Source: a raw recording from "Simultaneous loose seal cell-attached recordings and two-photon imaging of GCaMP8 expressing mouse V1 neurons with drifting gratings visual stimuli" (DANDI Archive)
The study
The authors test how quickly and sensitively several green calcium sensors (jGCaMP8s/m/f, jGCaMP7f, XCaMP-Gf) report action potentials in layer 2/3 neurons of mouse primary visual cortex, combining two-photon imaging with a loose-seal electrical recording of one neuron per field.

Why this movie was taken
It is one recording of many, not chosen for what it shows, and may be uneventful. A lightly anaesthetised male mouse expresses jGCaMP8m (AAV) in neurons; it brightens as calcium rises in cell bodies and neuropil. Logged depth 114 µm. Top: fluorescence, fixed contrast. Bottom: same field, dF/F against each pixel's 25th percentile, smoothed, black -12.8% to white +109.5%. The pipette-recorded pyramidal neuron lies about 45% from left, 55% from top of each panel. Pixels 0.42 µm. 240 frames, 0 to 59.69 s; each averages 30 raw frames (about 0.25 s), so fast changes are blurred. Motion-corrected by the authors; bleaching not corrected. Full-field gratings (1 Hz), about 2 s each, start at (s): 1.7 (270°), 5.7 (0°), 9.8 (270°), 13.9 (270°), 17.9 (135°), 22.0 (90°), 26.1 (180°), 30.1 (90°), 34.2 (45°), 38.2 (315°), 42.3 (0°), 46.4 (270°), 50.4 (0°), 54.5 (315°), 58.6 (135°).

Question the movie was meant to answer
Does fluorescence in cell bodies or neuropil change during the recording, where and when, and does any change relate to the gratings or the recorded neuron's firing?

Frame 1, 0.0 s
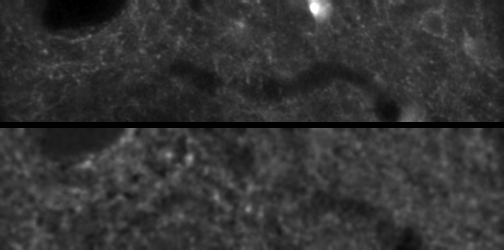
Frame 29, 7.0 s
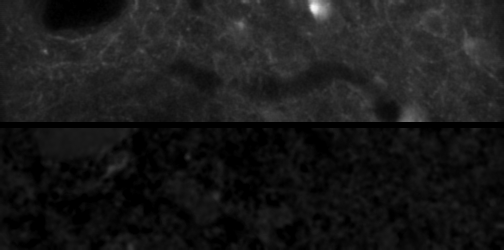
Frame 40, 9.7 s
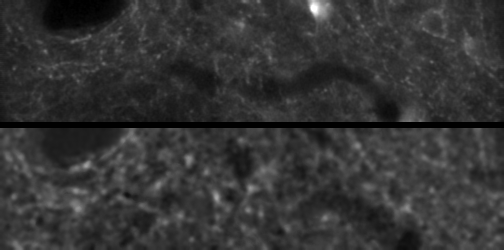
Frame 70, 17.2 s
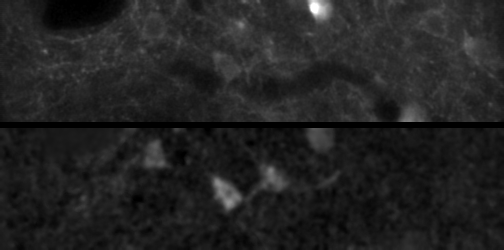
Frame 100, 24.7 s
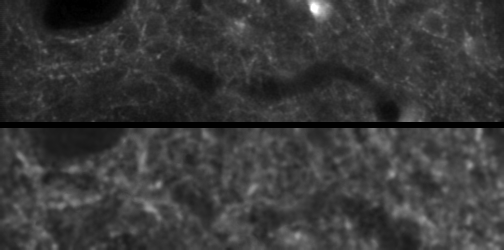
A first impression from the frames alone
Central neuron changes from a dark hole in active neuropil to a repeatedly active cell after about 18 s. Seen: from about 1.5 to 17.2 s the dF/F map is dark at this soma, below its surroundings, even while neuropil is active (3.2, 9.7, 10.0, 13.5, 17.0 s). From the loading at 18.2 s onward it is often raised, and it still glows in quiet neuropil at 37.5, 40.7 and 54.4 s. Bleaching would act the other way. Inference: the cell may have entered a more excitable or more strongly driven state, or it drifted slowly into focus. This weakens the notes' tuning claim: all four 135° and 315° trials (17.9 s and later) fall in its active epoch, so the earlier 270° and 0° trials are weak evidence that it ignores those directions.

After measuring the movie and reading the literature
Quiet neuron's dark-to-bright change has ordinary causes
A nerve cell that looks like a dark hole for 18 seconds and then glows is most simply a sparsely firing cell that had not yet been shown the gratings it seems to prefer, with the darkness mostly made by the way the picture was scaled and part of the later glow probably from a slow focus drift.

What cannot be tested comes first. This is one cell in one minute; no 135/315° grating precedes 17.9 s, the earlier raw frames are not supplied, and z was not measured.

The first reader saw correctly. The soma is darker than its surroundings in 97% of frames before 17.8 s (-8.7 points), then fires large events and keeps a raised floor. The events share one footprint with proximal dendrites, so they come from one real cell.

A change of state is not required. Only 270° and 0° gratings came early, and the first large event falls in the 18.2 s bin, just after the first 135° onset. Using only the 11 later trials, as the reader asked, all 4 of 4 135/315° onset responses exceed all 7 others (+32% against +3%, P=1/330). But that axis was picked from these data: corrected for choice of axis P is 0.10 at onset and 0.03-0.14 over the whole grating, and one 45° trial answers late and strongly (+20%). Tuning is suggestive only. More directly, 0/270° responses do not change measurably from before (n=4) to after (n=3; +2.3 points, P=0.26), and quiet-time variability does not rise. These tests are small.

Large events outside preferred gratings come only after 18 s. With 3-5 events that gap has P 0.07-0.21; counting 6-8 peaks, some clustered, it falls to 0.015-0.08. This is the best evidence for a state change. Against it, 4 small events with the same footprint occur before 18 s, and 10 of 20 selected sites in other movies first became strongly active after 17.9 s, in 3 of 5 movies (a rough count).

The projection did shape the picture. Later activity raises this cell's whole-clip 25th percentile, darkening its early frames; an early baseline shrinks the hole to -3.5 points, or -7.3 in active neuropil. That remainder matches four other somata, which show 0.55-0.79 of the neuropil's fractional swing. Scaling does not make the late glow, and averaging to 0.25 s cannot create it, though it may hide small early spikes.

The floor rise of about 5-10% exceeds nearly all random discs. A static-pattern index changes alike in four strips of the field and explains 72% of it in quiet frames; event history explains up to 68%, both 80%. Axial drift is the inferred reading. Against it, the floor does not follow the index inside quiet windows, and landmark sharpness is mixed.

The source passages read do not describe this cell. Neuropil contamination, z-motion brightness shifts and stronger neuropil than soma responses are published. Verdict: true observation; most likely ordinary causes, about 80%.

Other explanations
A. Shift to a more excitable or driven state at about 18 s: about 12%. For: all large off-preference events come after 18 s (P 0.015-0.21 depending on counting); the corrected tuning test is weak. Against: 0/270° trials do not change measurably (4 before, 3 after); quiet variability does not rise; 4 small same-footprint events before 18 s; 10 of 20 sites elsewhere also start late.
B. Drift into focus as sole cause: about 3%. For: whole-field slow change, fastest near 20 s; floor rises in the diffuse body, hardly in the spot. Against: +250 units within one bin; same footprint at 18.2 and 58.9 s (r 0.96, 0.95). It probably contributes to the floor, although within 22-34.5 and 44-53 s the floor does not follow the index (r -0.25, 0.0).
C. Slow calcium tail alone explains the floor: about 15%, for the floor only. For: floor map resembles event map (r 0.47-0.62); floor falls 7.3 to 5.4% over 24-33 s while the index rises. Against: tens of seconds is long for this sensor; the spot returns nearly to baseline.
D. True suppression in the hole: about 3%. Against: soma rises with neuropil (early r=0.90), with a smaller fraction.

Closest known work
Nearest: PMC5823956, FISSA (opened, passages): out-of-focus neuropil contaminates somata, and subtraction can give negative signals when neuropil exceeds soma; same class as the hole, but here it comes from per-pixel percentile scaling. PMC7318612 (opened, passages): few-micron z-motion brightens some ROIs and dims others in mouse V1; same class as the floor change, but locomotion-driven boutons with measured z. PMC5519560 (opened, passages): in lightly anaesthetised V1 neuropil responds more strongly and reliably than somata; no dark-to-bright switch. PMC10060165 (opened, passages): same preparation and sensor; orientation preference and neuropil correction; not this cell. PMC5039332 (abstract opening only): orientation selectivity in mouse V1. Left as new: only a particular example, nothing general.

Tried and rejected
Lateral motion, repeated frames, soma saturation: none. Bleaching: change is upward and the field is flat. General floor shift: random discs centre on 0, 5-95% -3.7 to +5.0. Focus as sole cause: rejected by sudden onset and stable footprint. Scaling as cause of the late glow: rejected, the late difference stays positive with an early baseline. Recorded neuron's floor: no clear trend. Landmark sharpness: mixed, so it gives no drift direction and does not itself confirm defocus. Vessel-core brightness rose in the last block only (192 against 159-176), which is not a clean z signal. Automatic counts in rec_15972052 and rec_15971998 were noisy and not used.

